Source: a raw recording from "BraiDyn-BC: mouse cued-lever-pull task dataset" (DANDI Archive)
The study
25 water-restricted, head-fixed mice learned over 15 sessions to pull a lever with the right forelimb within 1 s of a tone and hold it for a water drop, during wide-field calcium imaging of the dorsal cortex. The mice were also imaged at rest and, after training, under anaesthesia with sensory stimulation.

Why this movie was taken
It is one of many recordings collected to relate cortex-wide activity to movement and learning; this excerpt was not chosen for what it shows. Awake female VG1-GC#119 (VGluT1-Cre::Ai162), training day 11. GCaMP6s in excitatory neurons reports population calcium through the intact skull. Left panel: blue-excited fluorescence. Right: blue minus violet dF/F against each pixel's 25th percentile in the clip, black -5.9% to white +25.6%; some blood-flow signal remains on vessels. Olfactory bulbs top, visual cortex bottom, left hemisphere left. 199 frames, 0-59.4 s, 9 raw frames averaged per frame (about 0.3 s); no scale. Tones at 3.9, 22.1, 48.4 and 57.4 s (successful pulls; water 4.5, 22.6, 48.6, 57.8 s) and 35.0 s (missed). Pulling and licking bouts, often overlapping, also occur between tones; the longest are about 22.5-27 and 48.5-54 s.

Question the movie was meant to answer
Does cortical activity change around tones, pulls, licking and water, and if so where and when?

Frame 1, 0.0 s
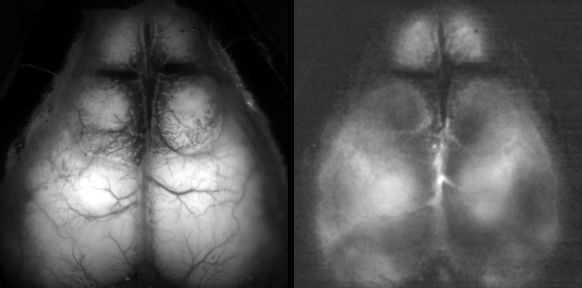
The dorsal cortex of an awake mouse is imaged through intact skull, with GCaMP6s in VGluT1 excitatory neurons. When these neurons fire, calcium enters and the sensor brightens within a few hundred milliseconds, then decays more slowly, so each pixel sums many cell bodies, dendrites and axons, mostly from superficial layers. Behind the olfactory bulbs lie the frontal motor areas, then the limb, trunk and face somatosensory areas, with visual cortex at the back. Callosal fibres and shared thalamic and neuromodulatory input normally couple the hemispheres. A trained tone-pull-lick sequence should engage auditory, forelimb and orofacial motor, and somatosensory circuits; the question is which areas respond, and when.

Nearly four seconds before the first tone, the cortex is already active because the mouse is in an uncued bout: it is pulling the lever and starts licking within this frame. Broad, roughly mirror-image domains over central-to-parietal cortex, probably including limb and trunk somatosensory areas, stand above their own low baseline, as do both bulbs, while medial frontal and much of the posterior medial cortex are lower. Motor commands, limb and mouth feedback and arousal could all contribute to this pattern. Sniffing could drive the bulbs, but breathing is not recorded. The sharp midline streak and its side branch follow the sagittal sinus and a draining vein, so they report residual blood-flow signal rather than firing.

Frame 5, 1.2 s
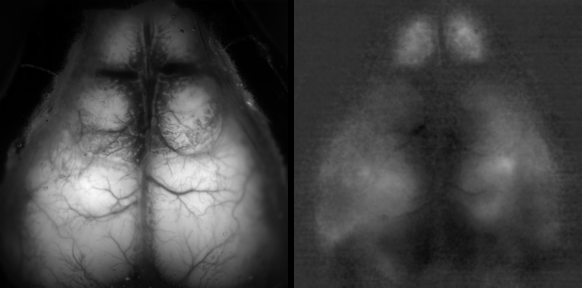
The cortex is winding down as an uncued bout ends, more than two seconds before any tone; pulling stops at about 0.6 s and licking at 1.2 s. The mirror-image parietal domains still carry about 80% of their starting signal at 0.6 s, when medial frontal cortex has lost more than half, and by 1.2 s they too are below half. With the drive gone, excitatory neurons pump and buffer calcium back down and GCaMP6s releases it over several hundred milliseconds, so this fade lags the drop in firing. The bilateral timing suggests a shared input ending, probably the pull with its feedback and any accompanying arousal.

The decline is not uniform. A small patch in right lateral somatosensory cortex still stands out at 1.2 s, perhaps limb or whisker cortex with some remaining input. The olfactory bulbs lose only about a third of their signal and then hold, so they do not simply follow the cortical fade; breathing or sniffing is a plausible drive. The sinus signal fades as the pull stops, vanishing by about 0.9 s; it is vascular, and changing blood volume may exaggerate the medial fall.

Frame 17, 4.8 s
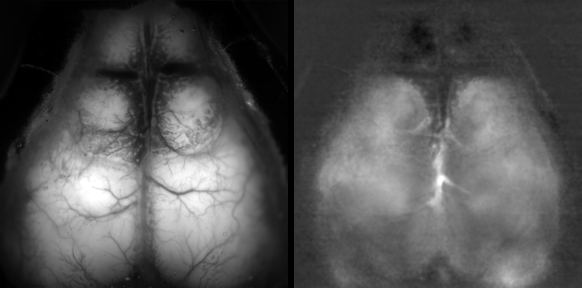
The cortex moves from a quiet, midline-dominated state into a broad task response. Its residual activity is gone by about 2.4 s, when both retrosplenial cortices begin to rise while lateral and visual areas sit low. By 3.6 s medial frontal (secondary motor) cortex has joined, more strongly on the right, and right lateral cortex is rising. All this precedes the 3.9 s tone, so it is not tone-evoked. The mouse is neither pulling nor licking and its body is nearly still, so the retrosplenial and frontal rise may be spontaneous or anticipatory.

Right visual cortex jumps from below baseline in the frame that contains the tone (3.9-4.2 s) and keeps climbing to about 12% by 4.5 s. Its first steps come before the recorded pull and licks at 4.4 s, so tone-linked arousal or preparation is possible. Between 4.2 and 4.8 s, as pulling, licking and then water begin, activity spreads across frontal, somatosensory and lateral cortex of both hemispheres, and retrosplenial cortex no longer stands out. Pulling, licking and arousal probably combine here; the bilateral spread argues against forelimb output alone.

The sinus signal returns with this bout, as it did during the bout at 0 s. The bulbs fell as medial cortex rose, so they do not share its drive.

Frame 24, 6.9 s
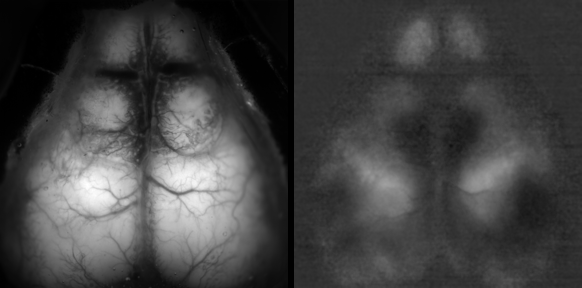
The cortex narrows from its broad response to a somatosensory pattern while the mouse is still pulling and drinking. Medial frontal and lateral activity stays strong through about 5.1-5.4 s, roughly 0.6-0.9 s after water, then recedes although pulling and licking continue to 6.6 s; by 6.9 s medial motor cortex is among the lowest regions. Its early peak may therefore reflect movement onset or arousal more than sustained output. Mirror-image oblique bands, probably limb and trunk somatosensory cortex, ease to about 10% by 6.0 s, sharpen again by 6.6 s, and fall once the bout stops. Sensor decay could not produce that regrowth, so touch and proprioception from the continuing pulls probably drive it. Visual cortex brightens again on both sides near 6.0 s, then fades.

The bulbs climb from below baseline to clearly active by 6.9 s, trailing the parietal rise, so bulbs and parietal bands together recreate the 0 s pattern. Both times this pattern accompanies a pull and lick bout and its end; renewed sniffing may account for the bulbs.

The sinus signal outlasts the frontal decline and vanishes when the bout stops, so it fits movement-linked venous change, which could deepen the medial trough.

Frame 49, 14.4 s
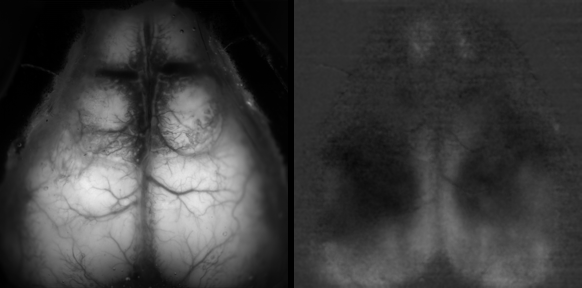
The cortex cycles through several bilateral states without a tone or water, some of them during uncued movement. A long bout of pulling and licking (8.1-10.8 s) comes with little cortical activity: parietal somatosensory cortex reaches only about 3-5% until 9.9 s, against 13% after the first reward. Body movement is modest in this bout, so pulling and licking alone do not guarantee a broad activation. As the bout ends, parietal bands and bulbs rise together and peak at 10.5 s, with the left band about twice as strong. This third pairing supports a recurring state that does not need a reward.

By 12.0 s, as another short bout starts, the pattern has switched: medial frontal cortex and paired lateral patches are active while parietal cortex between them is low. The patches are already visible at 11.7 s and fade by 12.6 s while pulling continues, so they mark the run-up to the bout more than the pull itself. They are probably whisker cortex, which is reciprocally connected with medial motor cortex, so whisking is a plausible cause; auditory cortex is less likely without a tone.

At 14.4 s retrosplenial and visual cortex dominate while somatosensory cortex sinks below its baseline, resembling the quiet state before the first tone. The sinus stays bright at 8.4-9.9 s, when the mouse moves but the cortex is barely active, so it follows pulling and licking rather than cortical firing.

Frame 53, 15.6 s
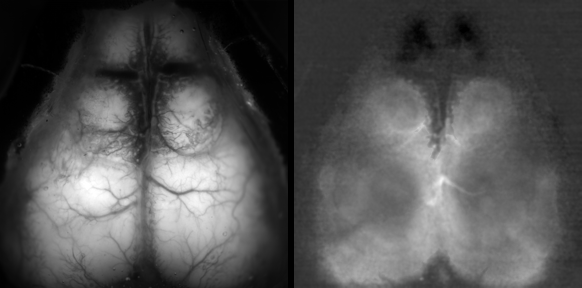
The cortex switches within about a second from its quiet retrosplenial-visual state to broad bilateral activation as an uncued pull and lick begin at 15.4 s, more than six seconds before the next tone. Visual cortex leads, brightening by 15.0 s, before the recorded movement, and more strongly on the left. Medial frontal (secondary motor) cortex and the lateral patches follow in the frame beginning at 15.3 s, and by 15.6 s activity covers most of the dorsal cortex, with parietal somatosensory cortex rising last and least.

This repeats the progression before and around the first tone, so a tone and water are not needed for such a spread. Self-initiated pulling and licking, with the arousal around them, can explain it. Visual cortex may lead because arousal or preparation modulates it before the limb moves.

The bulbs drop sharply below baseline by 15.0 s, before the frontal rise, perhaps through a change in breathing. The sinus and draining veins turn bright only at 15.6 s, just after the bout starts. The brain shows no measurable shift, so movement-linked venous volume is likelier than displacement or slow neurovascular coupling.

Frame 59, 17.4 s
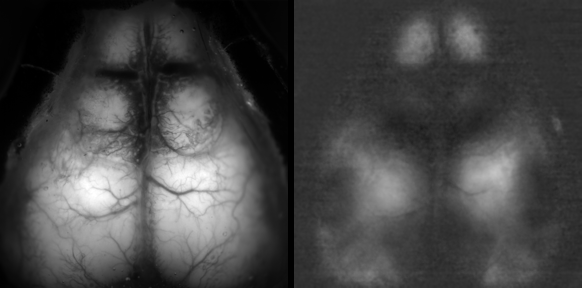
The cortex collapses from broad activation into the parietal-plus-bulb state within about two seconds, its fourth appearance, as the uncued pull and lick end at 16.3 s. Parietal somatosensory cortex, the last region to join, becomes the strongest: a left focus emerges at 15.9 s, the right band follows by 16.2-16.5 s, both peak near 16.5-17.1 s, and the right is the stronger by about 17.4 s. This cortex keeps rising just after the recorded bout while the rest declines, so it is probably receiving fresh input, perhaps touch or proprioception as limbs and trunk resettle, rather than decaying slowly. Frontal cortex dims from its medial edge by 16.2 s, retrosplenial cortex follows, and visual cortex lingers until about 17.1 s.

The same order followed the first reward, but here there was no water, so drinking is not required; a pull and lick bout ending with somatosensory feedback fits both. The bulbs swing from below baseline to strongly active between 15.9 and 16.8 s, slightly after the left parietal focus appears. The two are therefore associated but not simultaneous, perhaps because breathing changes after the body moves.

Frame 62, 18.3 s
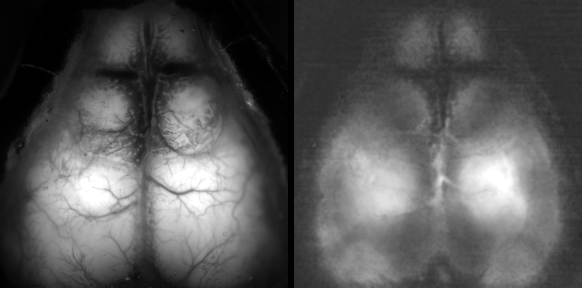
The parietal somatosensory cortex escalates instead of fading as another uncued bout begins, with pulling from 17.9 s and licking from 18.2 s. Through 17.7 s the mirror-image domains hold near 10-12% while frontal, lateral and visual cortex sink around them. Both domains then step up in the frame beginning at 18.0 s and by 18.3 s reach about 20% on the left and 23% on the right, with lateral and visual cortex recovering to about 10%. Doubling within about 0.6 s points to a fresh burst of firing, probably driven by the pull and accompanying body movement. A right-forelimb pull alone should favour the left hemisphere, so the right bias suggests that other limbs, the trunk or posture also contribute. Medial frontal cortex rises only modestly, unlike the broad activations near 4.8 and 15.6 s.

The bulbs dim by 18.0 s and stay lower as parietal cortex surges, so the two do not rise in step. The sinus and its side vein appear in the same frame as the surge, too soon to be a delayed blood response to it; movement could cause both, and could add to the cortex-wide brightening.

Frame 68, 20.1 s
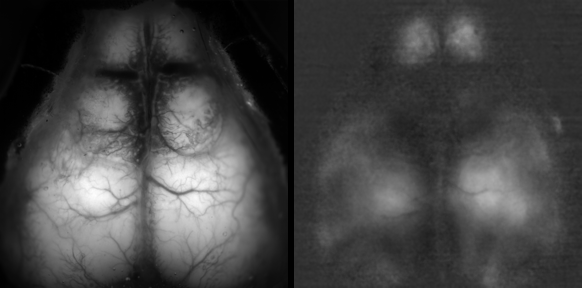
The parietal somatosensory activity peaks, outlasts the recorded pull and winds down, still two seconds before the next tone. Both domains are strongest at about 18.6-18.9 s, the right reaching the top of the display range, so its true peak and the side-to-side difference may be larger than they look. Pulling and licking stop at 18.8 s, yet both domains keep over 80% of their peak until 19.5 s, then fall to about half or less by 20.1 s. A sensor decaying after a brief burst would fall fastest at first, and the left domain has this shape without saturating. Neurons therefore probably kept firing until about 19.5 s, which fits the strongest body movement of the clip, recorded over 18-20 s. By 20.1 s the left domain has shrunk to a posteromedial focus, probably hindlimb or trunk cortex, while the right stays broader and stronger. This lasting asymmetry suggests unequal input, such as a one-sided posture or limb movement.

Frontal cortex brightens modestly at 18.6 s, while lateral somatosensory cortex reaches about 12%, its highest so far; both then fade, leaving medial frontal cortex among the lowest regions. The bulbs climb as parietal cortex falls, peaking near 19.8 s, again trailing it, perhaps with renewed sniffing. The sinus signal is gone by 19.2 s while parietal cortex remains bright, so vascular change cannot explain the sustained parietal signal.

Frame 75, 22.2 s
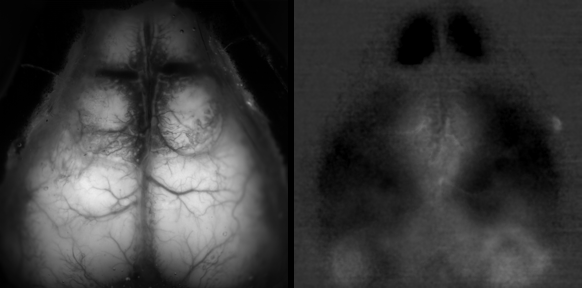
The cortex returns to its quiet, midline-dominated state, then visual cortex switches on around the tone. Both parietal domains lose most of their signal by 20.7 s, when firing has probably already dropped. Medial frontal (secondary motor) and retrosplenial cortex then rise on both sides from 21.0 s, together with a right lateral patch, and medial frontal cortex peaks at 21.3 s. The mouse is not pulling or licking, and the tone is still about a second away, so this is spontaneous or anticipatory rather than sound-evoked. Lateral somatosensory cortex sinks to its lowest by 21.9 s, and the bulbs fall far below baseline, as they did before the activation near 15.6 s.

Visual cortex goes from well below baseline at 21.6 s to bright at 22.2 s, more strongly on the right. Most of this step falls in the first frame after the 22.1 s tone, before the recorded pull (22.5 s) and licks (22.6 s), as on the right at the first tone. Tone-linked arousal or preparation is therefore possible, although the left side had lifted slightly by 21.9 s and a similar rise occurred without a tone at 15.0 s. Lateral cortex shows no clear auditory response yet. Fine medial vessels sharpen at 22.2 s, perhaps from movement as the pull begins.

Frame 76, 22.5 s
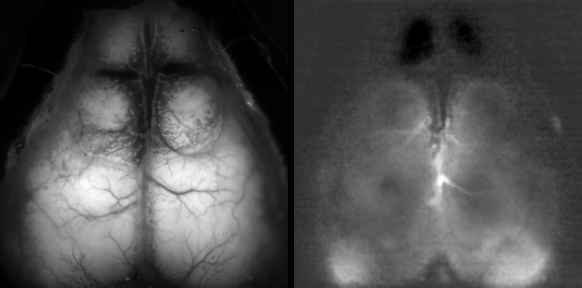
The cortex moves from a visual-led onset into broad bilateral activation as the mouse makes its successful pull, around the time water arrives (22.6 s). Frontal and lateral somatosensory cortex, well below baseline at 22.2 s, rise above it on both sides within about 0.3 s. Visual cortex climbs further and is now the most active region, with the left side joining the right. The parietal somatosensory cores lag as darker islands, so the order resembles the uncued activation at 15.0-15.6 s. This suggests that movement and arousal recruit much of the same network with or without a tone. The response is not confined to left forelimb cortex, as pull output alone would predict, and no separate auditory focus stands out.

The sinus and its side vein flare in the same step, too fast for a typical blood-flow response to this firing. Movement-linked venous change is likelier and could inflate medial brightness, but not the distant visual foci. The bulbs remain suppressed, though less deeply.

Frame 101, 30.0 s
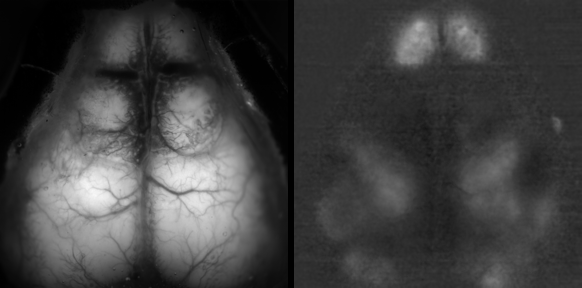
The parietal somatosensory cortex takes over from the broad activation and stays active, though unevenly, through the long pulling and licking bout. Its cores, still lagging at 22.5 s, are among the most active areas by 23.7 s, alongside frontal and visual cortex. Frontal cortex then recedes. Both parietal domains halve by 25.2-25.8 s, then climb again by 26.4-27.0 s, with the lead passing from left to right. Such regrowth cannot be GCaMP6s decay, so repeated touch and proprioception from limbs and trunk probably sustain them in pulses. Both fall by 27.6 s, just after the bout, leaving posterolateral patches (perhaps whisker cortex) and right visual cortex. They rebound by 28.8-29.1 s around another uncued pull and lick (28.1-28.7 s), then shrink to oblique bands by 30.0 s.

The bulbs recover by 23.7 s but stay weak during the bout, then brighten after it, dip around the uncued pull, and brighten again by 29.7 s. Drinking may alter breathing, with sniffing resuming afterward. The sinus signal fades with the bout and faintly returns at 28.2-28.8 s with the pull, so movement-linked blood-volume change may add to the parietal signal.

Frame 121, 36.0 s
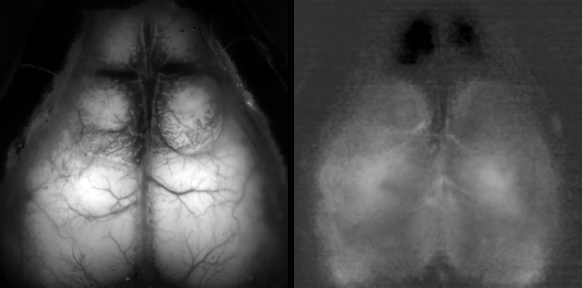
The cortex activates with one uncued bout, passes through a movement-free state, then activates broadly after the missed tone (35.0 s), so neither a successful pull nor water is required. At 30.9 s frontal, parietal and lateral cortex rise together on both sides as the mouse pulls and licks without a tone (30.6-31.2 s). The sinus does not flare, so this broad rise is unlikely to be mainly vascular. It fades by 32.1 s as the bulbs rebound. Medial frontal cortex and the paired lateral patches, probably whisker cortex, are active at 32.7-33.0 s, repeating the 12.0 s pairing but now without a pull or lick and with the body nearly still. This favours whisking over limb movement. Most of the cortex falls low at 33.9 s.

Retrosplenial and visual cortex brighten from 35.1 s and build until 35.7 s while the bulbs are far below baseline. This follows the tone and precedes the first lick (35.8 s), so it could include a tone response; in other head-fixed mice a licking-task tone activates auditory, then retrosplenial, then medial motor cortex (PMC13313688). The same pattern arose without a tone at 14.4-15.0 s, however, so it remains ambiguous. By 36.0 s, as licking and a late pull begin, activity spans both hemispheres and is strongest in parietal somatosensory cortex. Veins brighten too, so movement may inflate the medial signal.

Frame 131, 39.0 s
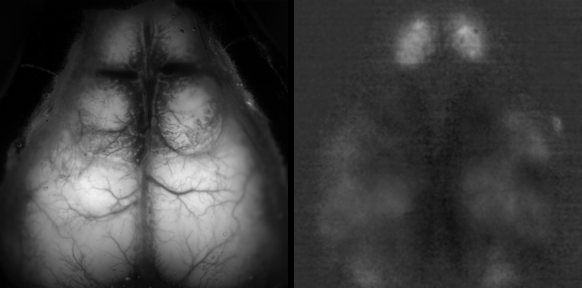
The missed-trial response peaks and runs down within about 3 s, passing through the same sequence as earlier activations. The mouse pulls too late for reward (36.1-37.5 s) and licks an empty spout. Frontal, lateral and especially parietal somatosensory cortex brighten further on both sides by 36.6 s. Medial frontal cortex then eases, while anterolateral frontal cortex and the parietal domains hold through 37.5 s and fall after pulling and licking stop. Limb and trunk feedback probably sustains the parietal part, and orofacial motor drive may sustain the anterolateral part. By 39.0 s only faint parietal, visual and right lateral patches remain. After the second reward, parietal activity lasted much longer, which fits continued pulling and licking, rather than the tone, sustaining it.

The bulbs rise from far below baseline at 36.3 s to strongly active by 37.5 s and peak near 38.4 s as cortex fades, perhaps as sniffing resumes.

The bright sinus and veins fade by 36.9 s, and the side vein becomes darker than its surroundings while parietal cortex stays bright, so residual venous signal cannot explain that persistence.

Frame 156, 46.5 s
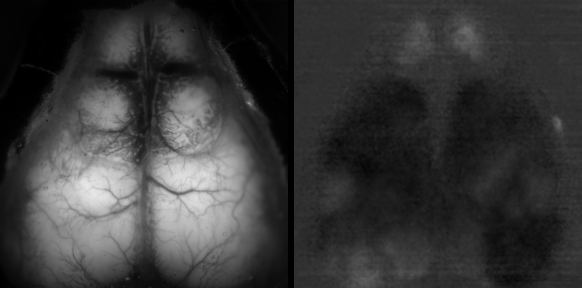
The cortex runs through two similar cycles about 4 s apart, each built around a short uncued pull and lick (40.2-40.8 and 44.2-44.7 s), then falls quiet nearly two seconds before the next tone. Before each bout almost the whole dorsal cortex sinks well below baseline, and at 43.5-43.8 s it reaches the deepest and widest trough so far, with bulbs also dark. Excitatory firing has probably dropped across areas, though blood volume may deepen the signal. As pulling starts, the sinus and veins brighten and modest activity appears, medial frontal in the first cycle and retrosplenial with anterolateral frontal in the second. By 41.4 and again by 45.3 s, parietal somatosensory, posterolateral and visual cortex are active on both sides with the bulbs, and the right parietal domain is much the stronger the second time. The veins have faded by each parietal peak, so residual venous signal does not explain it.

Between cycles, at 42.6 s, paired medial frontal and lateral patches appear with parietal cortex low, as at 12.0 and 33.0 s. There is no pull or lick and little body movement, supporting a recurring, probably whisking-related state.

The bulbs begin to darken 0.3-0.6 s before the veins brighten in both cycles, so the venous change does not cause the dip; breathing or a slower blood-volume change could. By 46.5 s frontal and right posterolateral cortex are very low, with only faint right parietal and left visual activity.

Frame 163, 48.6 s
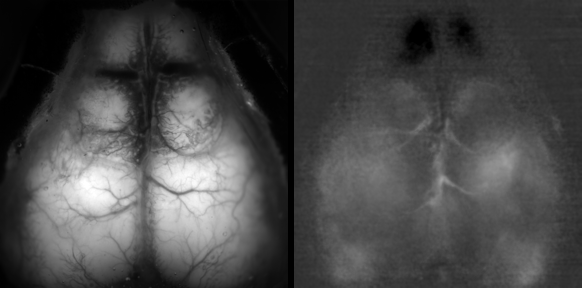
The cortex starts to activate before the tone (48.4 s), then spreads widely as the mouse pulls and licks (from 48.5 s) and receives water. It is quietest around 47.1-47.4 s, with parietal and lateral somatosensory cortex lowest. By 48.0 s visual foci on both sides and a left medial motor patch have brightened, so the tone cannot have started this rise. Water comes only about 0.2 s after the tone, so the mouse was perhaps already preparing a movement.

At 48.3 s a right parietal focus, probably limb cortex, appears beside a still-dark medial core. It is the strongest cortical focus by 48.6 s, when frontal and left lateral cortex have also risen. Unlike at 22.5 s, part of parietal cortex joins early, and on the side of the pulling limb, so posture or the other forelimb may contribute.

The bulbs fall far below baseline by 47.1 s, over a second before the sinus and veins flare at bout onset, which fits separate, perhaps respiratory, control.

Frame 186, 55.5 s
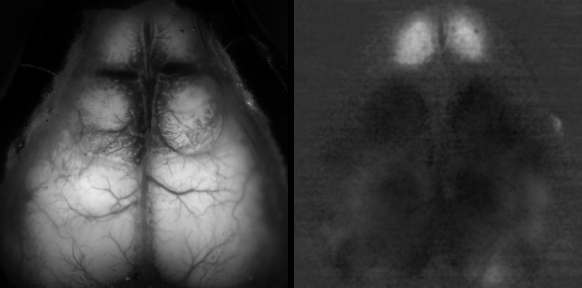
The parietal somatosensory cortex stays active through the pulling and licking bout, then nearly the whole dorsal cortex falls quiet after it. Frontal and lateral cortex peak near 49.2 s and ease, while both parietal domains peak at 49.5-49.8 s and hold through 54.3 s, which again points to repeated limb and trunk input rather than sensor decay. Their balance reverses: the right leads at 49.8-51.0 s, the two are similar at 52.2 s, and a left focus dominates by 54.3 s. Input has probably shifted between body sides, perhaps with posture or limb use, so the early right bias is not a fixed feature of pulling. Medial motor cortex stays comparatively low after its early peak.

Pulling and licking stop at about 53.9 s, but the parietal domains are still near full strength at 54.3 s and drop only between 54.6 and 55.2 s. Parietal neurons therefore probably kept firing for about half a second after the recorded bout, perhaps as the limbs and trunk resettled. By 55.5 s both domains are below baseline, with only a right visual patch and faint right lateral signal left; blood-volume change may deepen this trough.

The bulbs climb in the later part of the bout and are strongest just after it, at 55.2 s, so drinking does not necessarily keep them weak. The sinus signal returns at 52.2 s but is dark by 54.3 s, so it cannot explain the left-sided rise.

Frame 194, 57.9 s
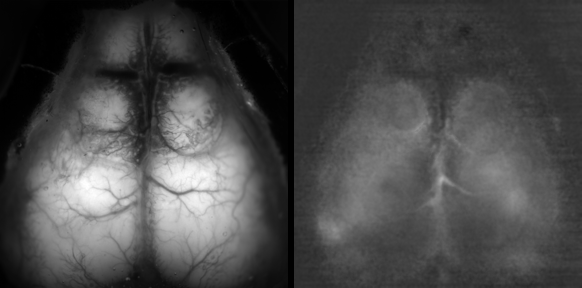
The cortex passes through one more whisking-like state, falls quiet, then activates broadly with the last successful pull. At 55.8 s medial frontal and retrosplenial cortex and the paired lateral patches light up around dark parietal cores, so the quiet at 55.5 s was only a brief trough. This resembles 12.0, 33.0 and 42.6 s, but with stronger retrosplenial activity, and again there is no recorded pull or lick. It is gone by 56.4 s, and lateral somatosensory cortex is lowest at 56.7 s.

Frontal cortex has begun a faint recovery by 57.0 s, before the 57.4 s tone. In the frame that contains the tone (57.3-57.6 s), mirror-image posterolateral patches brighten by about 3-4% while most other cortex dims or stays flat. This comes before the recorded licks (57.7 s) and pull (57.8 s), and it is among the sharpest local rises in these patches so far. A tone-evoked auditory or neighbouring association response is therefore plausible, although similar patches have appeared without a tone, and whisker input remains possible. By 57.6 s they have grown into oblique bands and the left medial motor region is active, while left visual cortex stays dark, so visual cortex does not always lead. By 57.9 s, just after water, activity covers frontal and lateral cortex, with the left posterolateral focus strongest.

The bulbs decline before the veins flare, again suggesting separate control.

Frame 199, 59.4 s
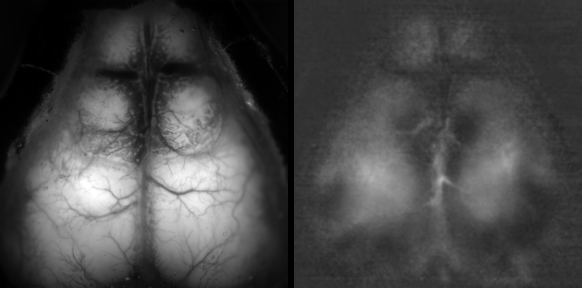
The cortex again narrows from broad activation to the parietal-plus-bulb state, within about 1.5 s of the last water delivery and while pulling and licking continue. A right parietal focus, probably limb cortex, strengthens by 58.5 s and the left domain follows by 58.8 s; both then spread posteromedially and are still active at 59.4 s. Meanwhile medial motor cortex sinks into paired dark cores, deeper on the right, and posterolateral cortex darkens. Limb and trunk feedback from the ongoing pull or from drinking posture probably sustains the parietal signal.

The left posterolateral focus fades by 59.1 s, a brief time course compatible with tone-evoked input but not specific to it. A right visual patch peaks near 58.5 s, so visual cortex joins late this time. The bulbs recover by 58.5 s while the sinus is brightest, further separating the two.

Across the clip, tones and pulls accompany broad bilateral activation followed by parietal persistence, but uncued bouts of pulling and licking share this sequence. Activity also scales with how much the body moves, so movement, its feedback and arousal probably explain much of it.

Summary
In this trained, awake mouse, excitatory neurons across the dorsal cortex move together through a few mostly mirror-image states, which GCaMP6s reports with a slow decay. In quiet periods activity is low, deeply so at 43.5-43.8 s, or confined to medial frontal, retrosplenial or visual cortex (2.4-3.6, 14.4, 21.3 s). When the mouse starts to pull and lick, activity usually spreads within about a second across frontal, lateral and often visual cortex. This happened around all four successful pulls (4.2-4.8, 22.5, 48.6, 57.9 s), with late pulling after the missed tone (36.0 s), and in uncued bouts (15.6, 30.9 s). One uncued bout with modest body movement was nearly silent (8.1-9.9 s), and cortical activity scales with body movement (correlation about 0.8 in 2 s steps). Medial frontal cortex usually recedes first, while parietal somatosensory cortex, probably limb and trunk areas, persists, sometimes 0.5-0.7 s beyond the bout (19.5, 54.3 s). A third state pairs medial frontal with lateral patches when the body is fairly still, perhaps during whisking (12.0, 33.0, 42.6, 55.8 s). The olfactory bulbs trail parietal activity by roughly a second. Motor commands, sensory feedback and arousal probably drive these switches.

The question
Partly. Cortical activity does change around task events: frontal, lateral and often visual cortex of both hemispheres activate within about 1 s of tone, pull and water (4.8, 22.5, 48.6, 57.9 s), and parietal cortex stays active, though unevenly, during pulling and licking (23.7-27.0, 49.8-54.3 s). The missed trial (36.0-37.5 s) and uncued bouts show that neither a timely pull, water nor a tone is needed, and point to movement. In another mouse, eight missed tones gave a cortex-wide change no larger than chance, while its one rewarded trial gave a broad rise. This movie cannot separate pull, lick and water: they overlap, and frames are 0.3 s long. Some rises precede the tone (3.6, 48.0 s). A few follow it but precede recorded movement: visual cortex (3.9, 22.2 s), retrosplenial and visual cortex (35.1-35.7 s) and posterolateral patches (57.3 s). These are candidate tone responses, but five tones are few and similar patterns occur without one.

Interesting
1. The olfactory bulbs fall below baseline before or as many activations begin (15.0, 22.2, 35.1, 43.5, 47.1 s), then rise about 0.9 s after parietal cortex. The dip is absent before some bouts (8.1, 12.0, 17.9 s). The same lag appeared in this mouse a day earlier in training (0.6 s). This could reflect breathing changes linked to arousal or action preparation. I am fairly sure of the association and unsure of the cause; blood volume could contribute. Record respiration, block a nostril, and image a calcium-insensitive fluorophore.

2. The parietal domains can be unequal, and the stronger side changes: right at 18.9, 45.3 and 49.8 s, left by 54.3 s, although the lever is always pulled with the right forelimb. Posture or use of other limbs could explain this. I am confident of the asymmetry, though display saturation obscures its size near 18.9 s. Track all limbs on video, map limb areas by touch, and briefly block limb sensation.

3. The sinus and veins brighten when pulling and licking bouts start, even when the cortex is barely active (8.4-9.9 s), and too fast for slow blood flow to follow firing. Jaw, neck or body movement may change venous filling. I am fairly sure of the timing; at rest before training, sustained pulling without licking brought no lasting rise, which hints at licking. Compare lick-only and pull-only trials with venous pressure or reflectance imaging.

